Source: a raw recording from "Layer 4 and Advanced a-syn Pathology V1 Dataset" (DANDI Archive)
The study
Alpha-synuclein preformed fibrils, which seed Lewy-like aggregates, were injected into mouse primary visual cortex (V1), and neuronal calcium was later imaged there in vivo. The collection was made to follow activity in layer 4 (Scnn1a-Cre:GCaMP8s mice, 3-6 months after injection) and at an advanced stage of pathology (Thy1-jRGECO1a mice, 11-13 months).

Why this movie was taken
It is one of many recordings, a spontaneous activity run in live Thy1-jRGECO1a mouse 1235, 12 months after injection. The file does not say whether this mouse got fibrils or was a control. Two-photon imaging shows jRGECO1a, a red calcium indicator in excitatory neurons that brightens when they fire; it does not label aggregates. Left: fluorescence, fixed contrast. Right: the same field as dF/F above each pixel's 30th percentile in this clip, 0% (black) to +27% (white); fine speckle is noise and embossed edges are tissue motion. The clip covers 0-59.6 s in 150 frames, 0.4 s apart, each averaging 4 raw frames (10 Hz), excerpted from a 3000-frame run. Frames were rigidly aligned and smoothed in space and time, so brief events are blurred. Bleaching is uncorrected. Scale is not recorded; the picture may be rotated or mirrored. Nobody chose the clip for its content; it may be uneventful.

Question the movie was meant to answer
What spontaneous calcium activity, if any, occurs in this field, where and when, and how do any events relate to one another?

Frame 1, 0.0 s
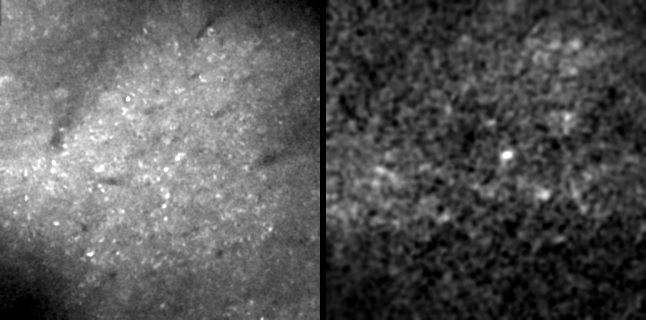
The excitatory neurons of this mouse's primary visual cortex carry jRGECO1a, which brightens when spikes open voltage-gated calcium channels and calcium enters; the signal then decays over some hundreds of milliseconds as pumps and buffers clear it. Cell bodies sit in a dense neuropil of dendrites and axons, whose pooled calcium gives the diffuse glow, while dark streaks are probably blood vessels or their shadows. Many small, steady bright specks stud the tissue. Some may be somata or processes, but jRGECO1a is known to accumulate in lysosomes, so baseline brightness need not mean firing, and it cannot be read as synuclein aggregates.

Without a visual stimulus, recurrent and thalamic input and behavioural state normally drive sparse firing, sometimes in shared bouts. The run asks how such activity is organised at 12 months, when synuclein pathology, if this animal was seeded, could alter excitability.

At the start activity is sparse: one compact site near the centre of the field is strongly above its own low baseline, probably a neuron that has just fired, with weaker sites nearby. Faintly raised, patchy neuropil on two flanks hints at shared local input, but one frame cannot separate this from noise or motion, or show whether these sites rise together.

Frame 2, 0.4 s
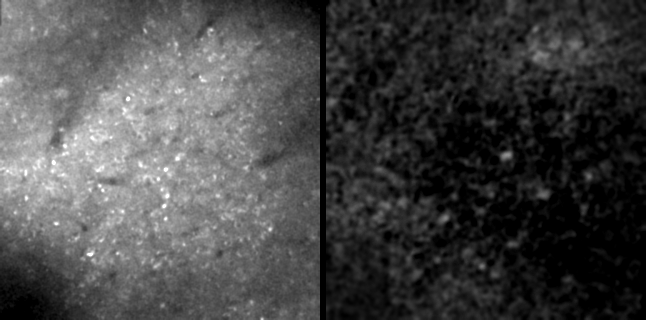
The neuron-like site near the centre is clearing calcium: its signal falls to roughly half within 0.4 s but stays above its surroundings, as expected if spiking has stopped or slowed while pumps and buffers remove calcium and jRGECO1a releases it. The raw fluorescence there also dims, so this is not only a shift in the dF/F background. The rise came before the clip, so how many spikes drove it is unknown.

Weaker neighbouring sites fade over the same interval, and the neuropil between them drops toward baseline, most strongly through the centre and one side. A patch on one flank and mottled neuropil on the opposite side persist faintly. This joint decline could be the tail of a shared bout of input, but a small focus shift could also dim many sites together, so it does not establish synchronous firing. No new site clearly switches on.

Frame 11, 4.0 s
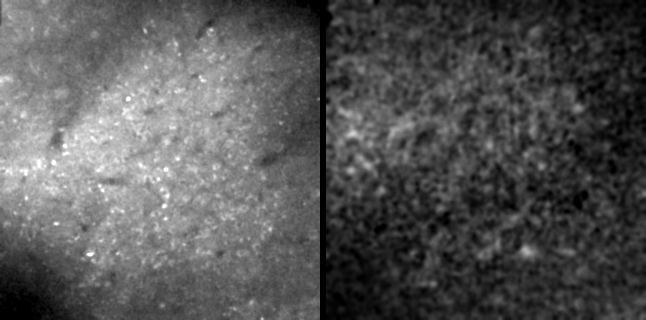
Individual neurons, or pieces of them, are firing in staggered turns rather than as one volley. The original central site is back near baseline by 0.8 s, as a separate site nearby comes on and stays raised to 1.6 s before fading. By 2.4 s two distant sites are strongly active: one at the edge of the field, raised until 3.2 s, and one in a loose cluster away from the centre that was already faintly raised. As that second site declines, another member of the loose cluster, some four to five soma-widths away, climbs from 2.4 to 3.6 s and is still raised at 4.0 s. Plateaus this long probably reflect repeated spiking, since in Thy1-jRGECO1a mice the signal halves within about 0.1-0.2 s once a response ends (PMC6181368), though the smoothing here stretches brief events. The succession could reflect shared local input, but the two are not immediate neighbours, and one pass does not show that one drives the other.

Neuropil, at its lowest around 0.8-1.2 s, recovers unevenly and is broadly raised at 4.0 s, most on one flank. This could be widespread synaptic and axonal input beginning, though the tissue also shifts slightly around 3.2 s, so movement may contribute.

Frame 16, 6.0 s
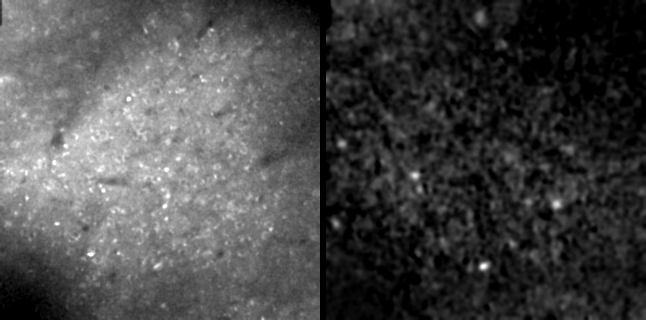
The neuropil on one flank stays raised for over a second and then falls back quickly, while compact sites switch on in a different pattern. The cluster member active at 4.0 s is fading by 4.4 s. On the raised flank, a group of spots and a short streak, possibly a dendrite or axon segment, brighten together at 4.4-4.8 s and merge into the diffuse glow by 5.2 s. By 6.0 s the neuropil signal is low across most of the field.

Shared synaptic input to that flank is the simpler reading: its glow reaches about 7% above its usual level, while steady bright specks there keep their contrast to within about 4% and the fine texture of the tissue hardly changes. The opposite half dims slightly meanwhile, so a small tilt is not excluded, but nothing else shows one.

A site at the far edge peaks at 5.6 s and declines; several scattered sites stand out at 5.6-6.0 s. One of them is the same spot that was strongly active at 2.4 s, so that cell, or part of it, probably fired again. The others may be neurons firing separately; their decay should help tell them from specks moving into focus.

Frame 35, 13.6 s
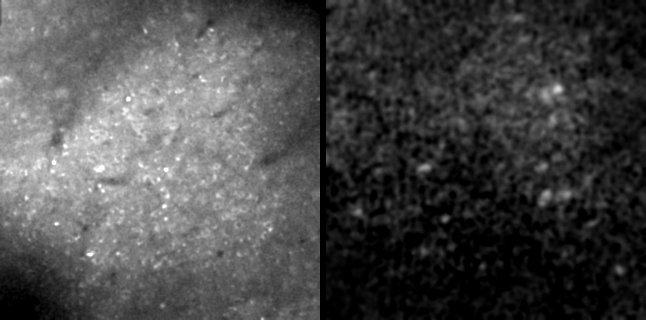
Single neurons, or parts of them, keep taking turns, and the turnover now favours firing over focus drift for several sites. Of those active at 6.0 s, two inner ones are gone by 7.2 s and an outer one is nearly so, while one near the field edge has strengthened; it too is quiet by 8.4 s. An isolated upper site reaches the display ceiling at 6.8-7.2 s and clears. The largest transient so far follows: a soma-sized site is rising by 7.6 s, stays at the ceiling from 8.0 to 8.8 s, visibly brightens in raw fluorescence and is cleared by 9.6 s, probably after a burst of spikes. A distant site takes over at 9.6-10.0 s. Two others, about four soma-widths apart, rise together at 11.2 s and peak at 11.6 s, one of them at the ceiling; they may share input or belong to one cell. The weaker of the pair is raised again at 13.6 s, so it probably fired twice.

At 12.4 s the glow over nearly the whole field sinks about 4% below its usual level, then recovers unevenly. Steady bright specks keep their brightness and the fine texture is unchanged, so a simple brightness change is ruled out and a large focus change unlikely; a brief shared lull in neuropil calcium is favoured. The modest group on one flank at 13.6 s appears as the neuropil recovers there, so shared input may contribute.

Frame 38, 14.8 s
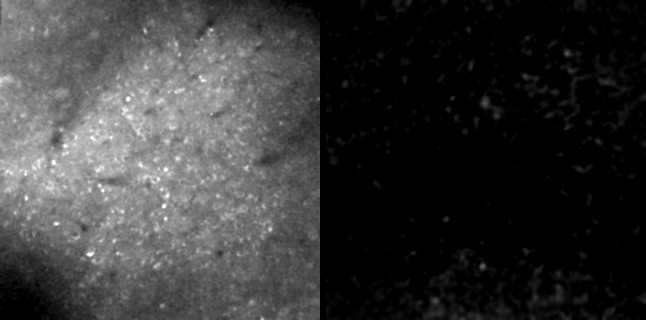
The neurons grouped on one flank do not rise and fall as a unit. The upper cluster is already fading at 14.0 s, while one member of the lower pair brightens further even as the surrounding neuropil drops. That mismatch favours a real calcium rise in at least that cell or process. It then fades by 14.4 s and is gone by 14.8 s, as is a site across the field that also dims in the raw fluorescence.

By 14.8 s almost the whole field sits at or below baseline, with the glow about 4% under its usual level. This is probably a real shared lull: the neuropil dims while steady bright specks keep their contrast and the fine texture of the tissue matches that before and after. In mouse V1 more generally, neuropil signals are far more coherent across a field than the firing of single cells (PMC5519560), so a joint fall without matched silence in each neuron would not be unusual. Small rings, probably somata with indicator-poor nuclei, and a thin process look clearer now, mostly as expected when the haze around them dims. At least one faint ring does seem newly visible, so a slight depth change cannot be excluded.

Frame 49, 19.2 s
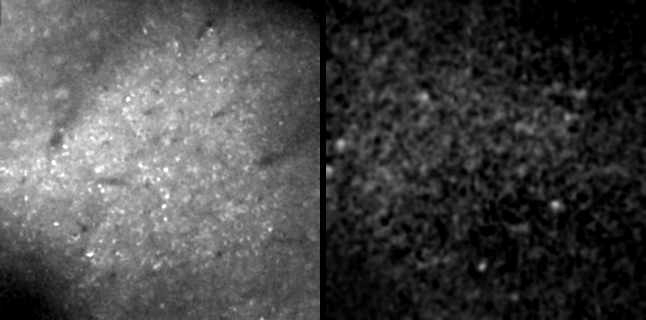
A small group of neurons, or parts of them, fires in overlapping turns while the surrounding neuropil is still low. One site is raised from 15.6 to 16.4 s, and by 16.8 s several sites in the same half of the field are up. The strongest of these fades as two others peak together at 17.2 s; both have cleared by 18.4 s. These two are the same pair that rose together at 11.2-11.6 s, so their joint activity has now repeated. They may share input, or could be two processes of one cell. Such different time courses among the other sites favour local calcium rises over a focus shift.

A more distant site, faintly raised at 14.8 s and then quiet, becomes strongly active at 17.6 s, peaks at 18.0-18.4 s and is fading at 19.2 s as another site comes on. It is the lower site already active at 2.4 and 6.0-6.8 s, so that cell probably fired again.

Neuropil signal recovers in patches and is broadly raised by 18.4-19.2 s. The tissue's fine texture stays the same during this recovery, so returning synaptic and axonal input is the likelier cause. The thin process and rings seen at 14.8 s look less distinct mainly because the glow around them is brighter, although a small movement remains possible.

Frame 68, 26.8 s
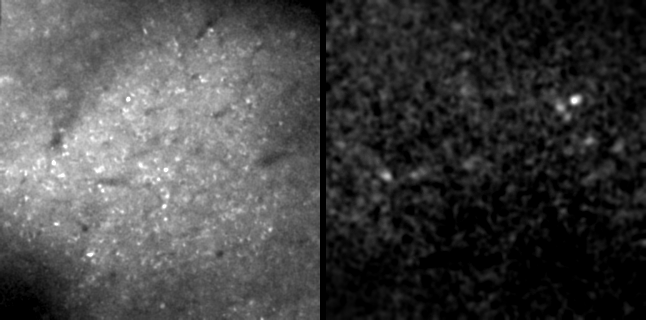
Several cells fire strongly in turn, with one looser shared bout. An upper site is at the display ceiling at 19.6-20.0 s, and the brighter member of the pair seen at 17.2 s fires again at 21.2 s. From 21.2 s a compact site on the opposite flank is at the ceiling and brightens in raw fluorescence; it is nearly quiet by 23.2 s. A second site nearer the centre peaks at 22.8-23.2 s as a small ring in the raw fluorescence, so it is probably a soma with an indicator-poor nucleus; it has mostly cleared by 24.4 s. Such isolated rise and clearance fits brief spike bursts.

At 22.8 s that soma is joined by two sites on the same flank, all strongly raised at once, as the neuropil brightens by about 4%. Some weaker sites persist at 24.4 s as others join. Shared input is therefore plausible, since the fine texture shows no clear break at that moment, but the bright surroundings also lift every site. Nearly everything drops at 25.6 s while steady specks keep their brightness, which fits neuropil calcium falling. At 21.6 s one half dims as the other rises; local input or a small tilt could do this.

By 26.4-26.8 s a tight cluster is active, its brightest member also visible in raw fluorescence, while nearby neuropil stays modest. This favours local firing, by neighbouring cells or parts of one cell.

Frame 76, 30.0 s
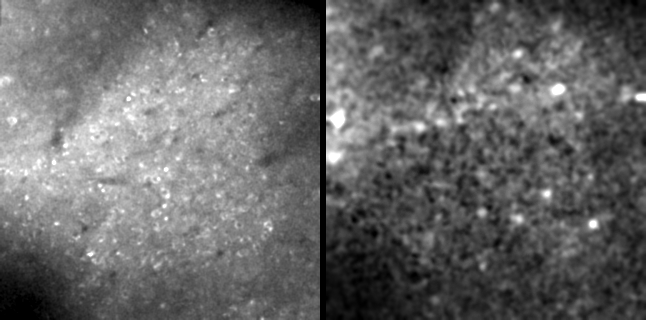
Local firing gives way to a broad rise in neuropil and somatic signal, probably a shared bout accompanied by some tissue movement. The cluster active at 26.8 s is nearly quiet by 27.2 s. On the opposite flank, a strongly raised site at 27.2 s gives way to an even stronger one almost beside it, which stays at the display ceiling from 28.4 to 29.2 s, brightens in raw fluorescence and largely fades by 29.6 s. It is the site that fired at 11.6, 17.2 and 21.2 s. Another site on that flank peaks at 27.6 s, and a distant pair climbs together from 28.0 to 28.8 s. Because the neuropil is low meanwhile, these are probably real calcium rises, but overlapping timing at two distant places does not show a connection.

From 29.6 s nearly all the tissue brightens, and by 30.0 s the glow is about 8% above its usual level, with ring-shaped somata lighting up at the edges. Almost all the steady specks remain in place with nearly unchanged contrast, so a different layer of cells has not replaced this one. The fine texture does change modestly, so the tissue has probably moved a little. A soma that brightens as a ring against unchanged neighbours fits calcium filling the cytoplasm around an indicator-poor nucleus, but movement could add to it. In mouse V1, running can both displace the focal plane by several microns (PMC7318612) and raise activity in a minority of excitatory cells in darkness (PMC5030095), so both may be happening.

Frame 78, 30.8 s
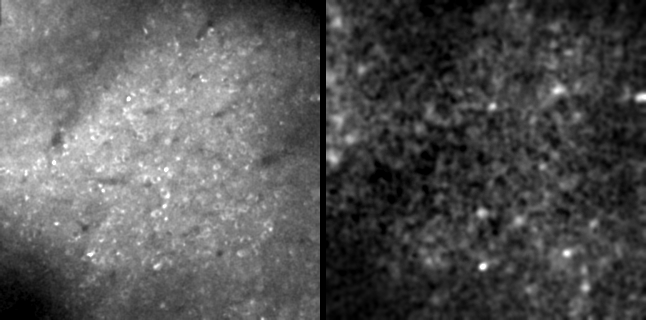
The broad calcium rise is ending while a few neurons hold or begin their own. The field-wide brightening holds at 30.4 s, then drops across most of the field by 30.8 s. Two brilliant sites on one edge stay near the ceiling until 30.4 s and then dim sharply together, and the large ring-shaped soma at one of them largely disappears from the raw fluorescence. A bright site at the opposite edge is still at the ceiling at 30.8 s. Such separate timing fits cells clearing calcium at their own pace better than one plane sliding through focus, although the fine texture of the tissue is still modestly altered at 30.4 s, so some movement contributes.

Against that falling background, two separated sites in the lower half are strong at 30.4 s and remain up at 30.8 s, both brighter in raw fluorescence, and a third near the centre persists as its surroundings darken. All three sit where earlier transients occurred, at 18.4, 11.6 and 23.2 s respectively, so these are probably repeat calcium rises in known active sites rather than newly focused cells. Their near-shared onset with the field-wide rise is suggestive of common input, but the accompanying movement keeps coordinated firing unproven.

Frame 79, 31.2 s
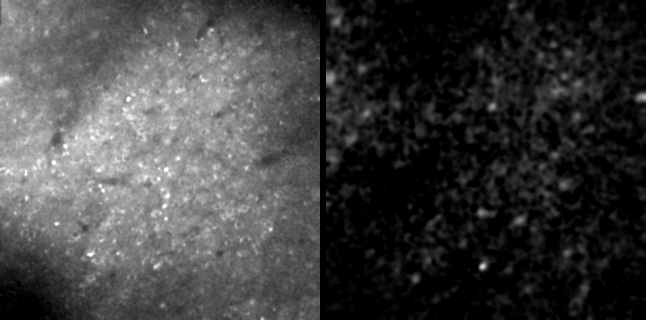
The shared rise ends, and the two lower sites that were strong together at 30.4 s now part ways. The neuropil falls again within 0.4 s, leaving much of the field near or below its own baseline, with the deepest loss toward one side and the lower margin. The steady specks keep their contrast and the fine texture is back to its usual match, so any movement has settled; calcium clearing from the neuropil as input ends explains much of the drop, with a small contribution from the tissue settling possible.

One lower site stays clearly raised and bright in the raw fluorescence, so that cell or process probably still holds calcium from recent or continuing spikes. Its partner loses most of its signal as its soma fades in the raw fluorescence. Because the partner's site was also active at 11.6 s, clearance after firing is the likelier reading, though movement may have added to the fall.

Two inner sites persist more weakly, and the stronger upper site is almost gone. No strong new firing appears.

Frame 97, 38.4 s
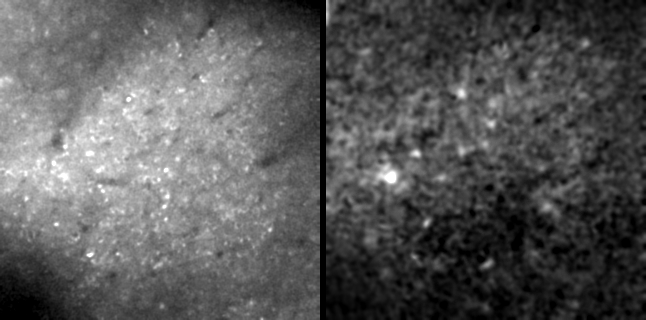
One cell, or part of one, in the lower half is firing repeatedly. The site that still held calcium at 31.2 s is quiet at 32.4 and 33.6 s, returns strongly at 34.8 s, and has largely cleared by 37.2 s. It stays raised at 36.0 s while almost all the neuropil is at or below baseline, which supports the earlier reading of local calcium entry over refocusing. Elsewhere an edge site is up at 33.6 and 34.8 s, and another inner site only at 36.0 s, so the staggered pattern persists.

At 37.2 s a modest site appears on the flank, and at 38.4 s a much stronger one sits almost on top of it, also bright in raw fluorescence: probably continued firing, or a close neighbour joining. The neuropil rises with it, mostly in the upper half, but several ringed somata become less distinct and new specks appear. Another depth shift, probably from movement, therefore likely contributes, so a network-wide burst is not established.

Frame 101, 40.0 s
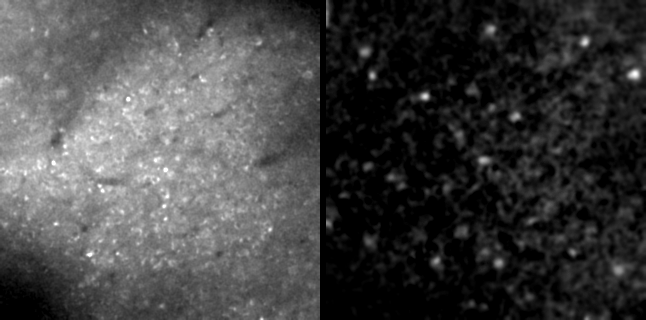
Several cells probably hold raised calcium in overlapping bouts, outlasting a broad neuropil fall that again looks like a depth shift. The strong flank site stays at the display ceiling until 39.2 s, weakens at 39.6 s and has almost cleared by 40.0 s; a plateau that long suggests repeated spiking rather than one brief burst. As it continues, a site in the upper part of the same flank comes on at 38.8 s, stays strong to 39.6 s and then fades, while a close neighbour joins at 39.2 s and lasts longer. These separate time courses favour local calcium entry.

On the opposite side, one site strengthens by 39.2 s and an edge site joins it. Both persist at 40.0 s, but the edge site now matches a ringed soma in the raw fluorescence, so it may partly be coming into focus. The neuropil drops from 39.6 s, most on the first flank, as bright specks fade and dark streaks sharpen. The scattered sites new at 40.0 s therefore cannot yet be called a coordinated volley.

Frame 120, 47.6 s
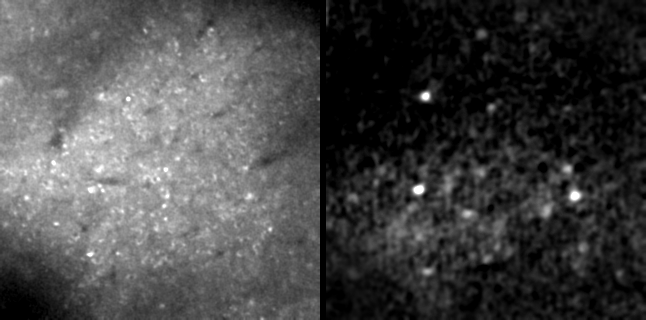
A few neurons keep firing briefly in different places while the surrounding neuropil rises and falls by region. Most sites raised at 40.0 s are gone by 41.2 s. The ringed edge soma strengthens as its surroundings darken and is quiet by 42.4 s, so real calcium entry now seems likelier than focus alone. Several lower sites are up together at 41.2 s, but within a raised band of neuropil, so a volley is unproven.

At 44.0 s nearly the whole field is at or below baseline. Steady specks and ringed somata keep or slightly gain contrast and the fine texture is unchanged, so this is better read as a lull in neuropil calcium than as a depth shift, although single cells could still be firing unseen. Two well-separated sites then stand out at 45.2 s and are nearly gone by 46.4 s, when a central site is active.

By 47.2-47.6 s three distant sites are near the display ceiling and brighter in raw fluorescence. One was also raised at 40.0 s and another at 21.6 s, so those cells probably fired again. They do not start together: the third site was already half raised at 46.4 s and reaches the ceiling last. The raised neuropil has swapped from the upper half at 45.2 s to the lower half; specks blur slightly at 47.6 s, so some movement is possible, and the shared timing does not establish coupling.

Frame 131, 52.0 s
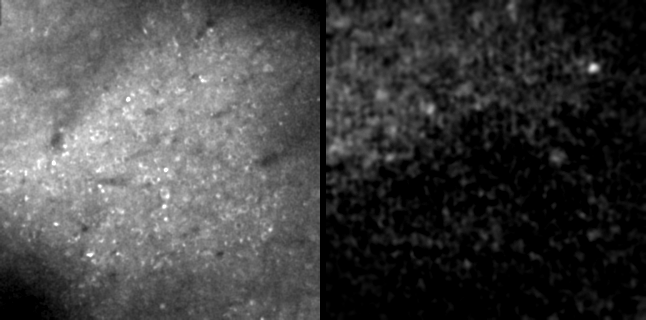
The three cells, or parts of cells, raised together at 47.6 s now part ways, which weakens any case for a coordinated volley. Two have almost cleared by 48.4 s, while the third stays near the display ceiling to 48.8 s, weakens by 49.2 s and is gone by 49.6 s. It probably fired for longer, since clearance alone should be similar in all three. A lower site also comes up briefly at 48.8 s.

Firing is then sparse and weak. A modest inner site spans 49.6-50.4 s, and another, faint at 50.4 s, stands out at 51.2 s and is gone by 52.0 s. An outer site, barely raised at 51.2 s, becomes strong at 52.0 s and is probably a new calcium rise.

The neuropil falls to baseline almost everywhere by 49.6 s, rises broadly at 50.4 s, drops, then returns only in the upper half. Across the fall and the rise, steady specks hold their brightness and the fine texture does not change, so a brief shared lull followed by renewed input is the likelier cause. At 52.0 s specks in the brighter half lose a little contrast, so a small movement may contribute there.

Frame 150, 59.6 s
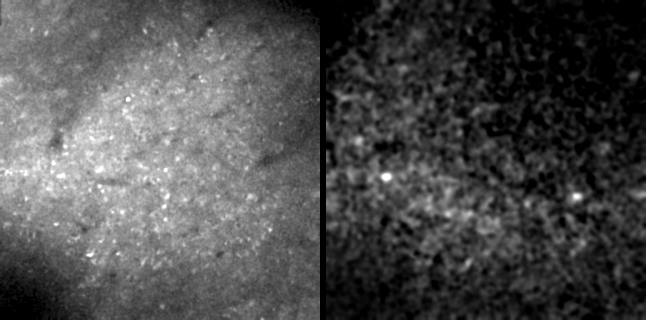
Individual neurons, or parts of them, keep firing at their own times to the end of the clip. The outer site strong at 52.0 s is quiet at 53.2 s and raised again at 54.4 s, so that cell probably fired twice. A corner site is at the display ceiling from 54.0 to 55.6 s and appears as a bright ringed soma in raw fluorescence, probably a sustained burst. It is still weakly raised at 56.0 s, when the neuropil is at or below baseline almost everywhere, which favours real calcium entry. The lower site of earlier bouts is active again around 55.2-55.6 s, and a few small lower sites stand out at 56.0 s and are gone by 57.2 s. On one flank a site is raised at 57.6-58.0 s, sinks by 58.8 s and rises to the ceiling at 59.6 s, so it probably fired twice unless a close neighbour took over; another neighbour is up around 58.4 s. As the clip ends, the opposite-flank site that fired at 21.6 and 47.6-48.8 s is rising again.

The raised neuropil moves from the upper half to the lower side and then spreads broadly. The fine texture matches its surroundings at the 56 s low, so changing neuropil input is likelier than a depth shift there, though slight movement is possible. Across the minute, sparse staggered firing in recurring sites is supported, against shared swings in neuropil; precisely coordinated volleys are not established, and no link to pathology can be drawn.

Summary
Excitatory neurons of visual cortex carry jRGECO1a, which brightens as spikes let calcium in and dims as pumps and buffers clear it. Over the minute, scattered cells, or parts of cells, fired in staggered turns above a fluctuating neuropil glow. A central site was clearing at 0-0.4 s. Compact sites then turned over every second or so, with strong transients at 6.8, 8.4, 11.6, 20.0, 21.6, 23.2 and 28.8 s. Many came from the same places: one lower site was active at 2.4, 6.4, 18.4, 30.8, 35.6 and 55.2 s. A flank site held calcium from 38.4 to 39.2 s, probably by repeated spiking. Three distant sites overlapped at 47.6 s but decayed separately, and a corner soma was strongly active from 54.0 to 55.6 s.

The neuropil glow swung between about 6% below and 8% above its usual level. At the lows near 12.4, 14.8, 25.6, 44, 49.6 and 56 s, steady bright specks kept their contrast and the fine texture did not change, so shared lulls in neuropil calcium are likelier than depth shifts. Near 30 and 39 s, the two highest peaks, the texture did change modestly, so the tissue probably moved as activity rose.

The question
The movie answers this partly. Sparse spontaneous activity does occur: compact sites rise and clear within about one to three seconds, spread across the field and mostly in turn. The best evidence is 8.0-9.6 s and 21.2-24.4 s, where sites brighten in raw fluorescence and clear, and 35-36 s, where one stays raised while neuropil is low. Sites are not fully independent. The number active at once varies about one and a half times as much as unrelated timing would give, and tends to be higher when the neuropil is bright; leaving out the moments of clear movement near 30 and 39 s does not remove this. Shared input or arousal could cause it, and smaller movements may add to it. One pair rose together at both 11.6 and 17.2 s. Precisely timed volleys are not established: the 47.6 s grouping came apart by 48.4 s. Treatment is unknown, so nothing can be concluded about pathology.

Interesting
1. Some sites recur. The lower site fires six times in the same place, an upper site at 6.8, 20.0, 40.4 and 47.6 s, and a flank site at 11.6, 17.2, 21.2 and 28.8 s. A small subset of neurons may fire disproportionately often. Confidence is high that the places recur, and moderate that each is one cell. Tracking segmented somata through all 3000 frames would test this.

2. Plateaus of about a second or more (38.4-39.2 s, 54.0-55.6 s) contrast with briefer transients. They could mean sustained spiking, or slow calcium clearance in some cells. Confidence is low, because smoothing blurs timing. Faster imaging with targeted electrical recording would separate these.

3. Neuropil brightening at 30 and 39 s coincides with many active sites and with tissue movement. Movement and arousal-related input may arrive together, which is a guess here. Running and pupil records, plus a calcium-insensitive reference fluorophore or volumetric imaging, would distinguish them.

